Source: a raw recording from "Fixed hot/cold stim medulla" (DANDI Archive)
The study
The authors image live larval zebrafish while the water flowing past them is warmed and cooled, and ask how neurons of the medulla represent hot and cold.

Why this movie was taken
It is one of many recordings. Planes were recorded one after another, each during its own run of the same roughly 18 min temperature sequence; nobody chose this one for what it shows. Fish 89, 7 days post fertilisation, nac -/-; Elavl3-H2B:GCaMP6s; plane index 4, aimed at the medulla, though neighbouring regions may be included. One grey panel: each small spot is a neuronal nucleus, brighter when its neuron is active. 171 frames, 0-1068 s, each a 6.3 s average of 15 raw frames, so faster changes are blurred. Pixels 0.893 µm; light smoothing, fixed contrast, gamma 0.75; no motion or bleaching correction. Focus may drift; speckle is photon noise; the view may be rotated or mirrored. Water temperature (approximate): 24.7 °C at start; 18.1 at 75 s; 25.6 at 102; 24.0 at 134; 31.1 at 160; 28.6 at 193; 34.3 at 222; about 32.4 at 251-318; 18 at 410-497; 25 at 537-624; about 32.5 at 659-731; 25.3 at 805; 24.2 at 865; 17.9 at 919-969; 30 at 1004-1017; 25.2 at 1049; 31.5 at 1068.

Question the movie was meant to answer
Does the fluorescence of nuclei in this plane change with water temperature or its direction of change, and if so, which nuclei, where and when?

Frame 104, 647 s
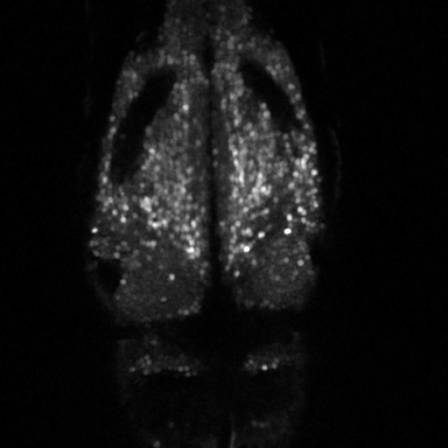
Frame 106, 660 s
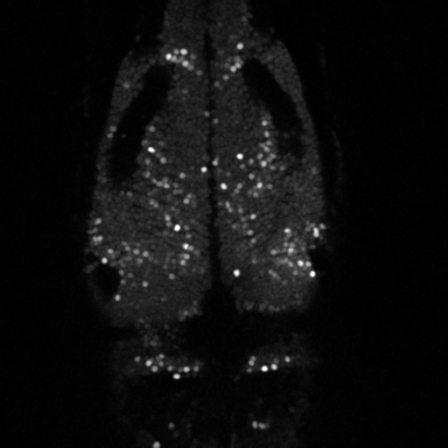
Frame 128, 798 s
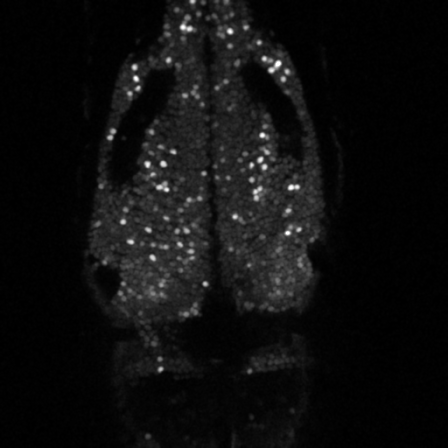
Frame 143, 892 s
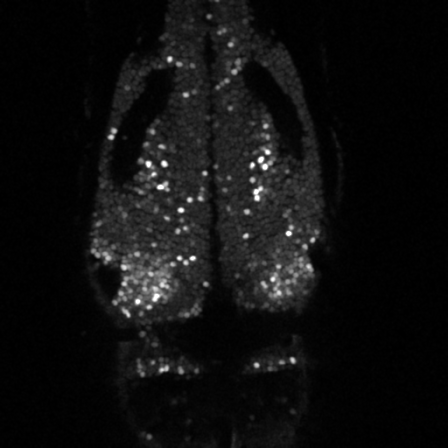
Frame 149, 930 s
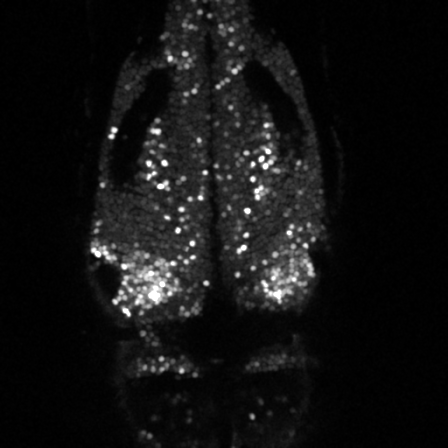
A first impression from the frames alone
Brief all-or-none recruitment of most of the medulla spares the thermal lobes. Seen: within one 6.3 s step at 647 s and again at 993 s, hundreds of nuclei brighten on both sides. The active territory stops sharply at the lobes' caudal border, a strip beside the midline stays darker, and the lobes and rostral band do not strengthen. By 660 and 1005 s it is nearly gone, although focus shifts exaggerate the loss. Nuclei are stretched at 993 s, which suggests movement. Inference: this is a vigorous swim or struggle state. If the lobes are cerebellar granule cells, the lack of recruitment is unexpected, because other work finds granule cells often active during swimming. The lobes may be a purely sensory population, may be inhibited during the struggle, or may not be cerebellar.

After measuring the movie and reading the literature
Sudden hindbrain bursts largely skip cold-responsive lobes
In one young zebrafish, most medulla neurons light up for a few seconds in occasional bursts, while only a minority of cells in two neighbouring lobes that respond strongly to cold water join in.

What is missing comes first. There is no tail record, no atlas registration, no faster imaging, and no second fish with these lobes in the plane. Movement, cerebellar identity and mechanism are therefore inferred.

What is seen: twice in this recording the medulla of a larval zebrafish brightens within one 6.3 s frame. At 647 and 993 s the columns jump to 2.3-2.6 and 3.3-3.4 times baseline while the rostrolateral lobes stay flat or nearly so, although the same lobes reach 4.4-6.0 in cold water. Nucleus by nucleus, 54/78 column nuclei brightened in each burst, against 8/49 and 2/49 lobe nuclei. Across three planes of this fish, 6 of 6 clear bursts recruited a smaller share of lobe or cold-cluster nuclei (4-31%) than of column nuclei (66-93%).

The claim has to be narrowed. Sparing is partial: up to 7/37, 14/43 and 8/26 cold-driven nuclei joined in planes 4, 0 and 8. Cold tuning is not what excludes cells, because 22/29 cold-driven nuclei in the columns joined. The midline strip is recruited in the larger burst, the rostral band rises shortly after onset, and the two bursts differ in extent, 37% versus 55% of blocks. In plane 8 the cold cluster may be another structure; in plane 16 the burst occupies a transverse band; cold and burst maps are opposed only in planes 4 and 0.

Could processing have made it? Nuclei are smeared in the onset frames and the left lobe's texture match drops to 0.52-0.61, so some movement or focus change is present. But the next frames are sharp and still bright, so it did not create the bursts. Averaging over 6.3 s and slow nuclear calcium could hide brief lobe activity, and that remains the main rival.

Bursts occur near starting temperature (plane 0) and during cooling (plane 8), but also at 993-999 s in 4 of 4 planes during fast rewarming. A vigorous swim or struggle fits best (about 0.65). Inhibition of the lobes is not supported: 16/37 cold-driven nuclei fell at 993 s, but the fall had begun before, the lobe mean paused its decay in the burst frame, and none fell at 647 s. Cerebellar identity rests on position and a nucleus-poor core in plane 0.

The nearest paper opened, PMC12393609, links hindbrain and some cerebellar groups to movement with the same indicator. What remains new is low recruitment of a cold-responsive lobe, in one fish. Key papers were closed and no source paper was found.

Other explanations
1. Lobes driven too weakly or briefly to show in slow nuclear GCaMP6s averaged over 6.3 s (about 0.4). For: minority recruitment in every plane (7/37, 14/43 and 8/26 cold-driven nuclei at most). Not excluded.
2. Purely thermal response to rapid warming causes the bursts (about 0.2). For: 993-999 s in 4/4 planes. Against: bursts at start temperature and during cooling.
3. Lobes actively inhibited (about 0.07). For: 16/37 cold-driven lobe nuclei fall below 0.67x at 993 s. Against: they were already falling (median 0.64 in the step before); the lobe mean paused its decay at the burst frame (step ratios 0.72, 0.69, then 1.00, then 0.80); no fall at 647 s, 0/37. The pause could be slight activation or blurred light from neighbours.
4. Motion or focus artefact makes the brightening (about 0.03). For: smearing and reduced left-lobe texture correlation. Against: bright, sharp nuclei in 105 and 160; no such bright resting plane among planes 0, 4, 8.
5. Seizure or spreading depolarisation (about 0.05 for fish 89). Fish 76's long whole-field events look different.

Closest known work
Nearest: PMC12393609 (opened, passages read). Same indicator and two-photon imaging, struggles classified by tail tracking, motor-associated groups in hindbrain including cerebellar Vglut2 areas. Differs: no thermal stimulus, and some cerebellar groups are motor-associated.
PMC6134141 (opened, passages): hindbrain cells correlated with swimming; cerebellar cells suppressed during visual motion. Differs: struggles excluded; suppression tied to the stimulus.
PMC11255392 (opened, passages): granule cells tonic and graded to light. Differs: not temperature, little behaviour.
PMC12151342 (opened, passages): thermal, motor and mixed-selectivity neurons. Differs: no such burst in the passages read.
PMC5444900 (abstract only): all Purkinje cells task-related.
Not readable: PMC5985529 and PMC7299501. Knogler 2017 not opened.
Left as new: low recruitment of a cold-responsive lobe during medullary bursts, in one fish.

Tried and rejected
Motion, focus or saturation as the source. 'All-or-none' (37% vs 55% of blocks). Constant midline sparing and an unaffected rostral band. Inhibition of the lobes: the fall precedes the burst and pauses during it. Complete sparing: 7/37, 14/43 and 8/26 cold-driven nuclei join at most. Cold tuning itself as the exclusion rule: 22/29 cold-driven column nuclei join. Fish 76 and fish 85 as replicates. A plane-8 step at frame 45 was borderline (0.50; 40/115 columns, 2/35 cluster) and was not counted.

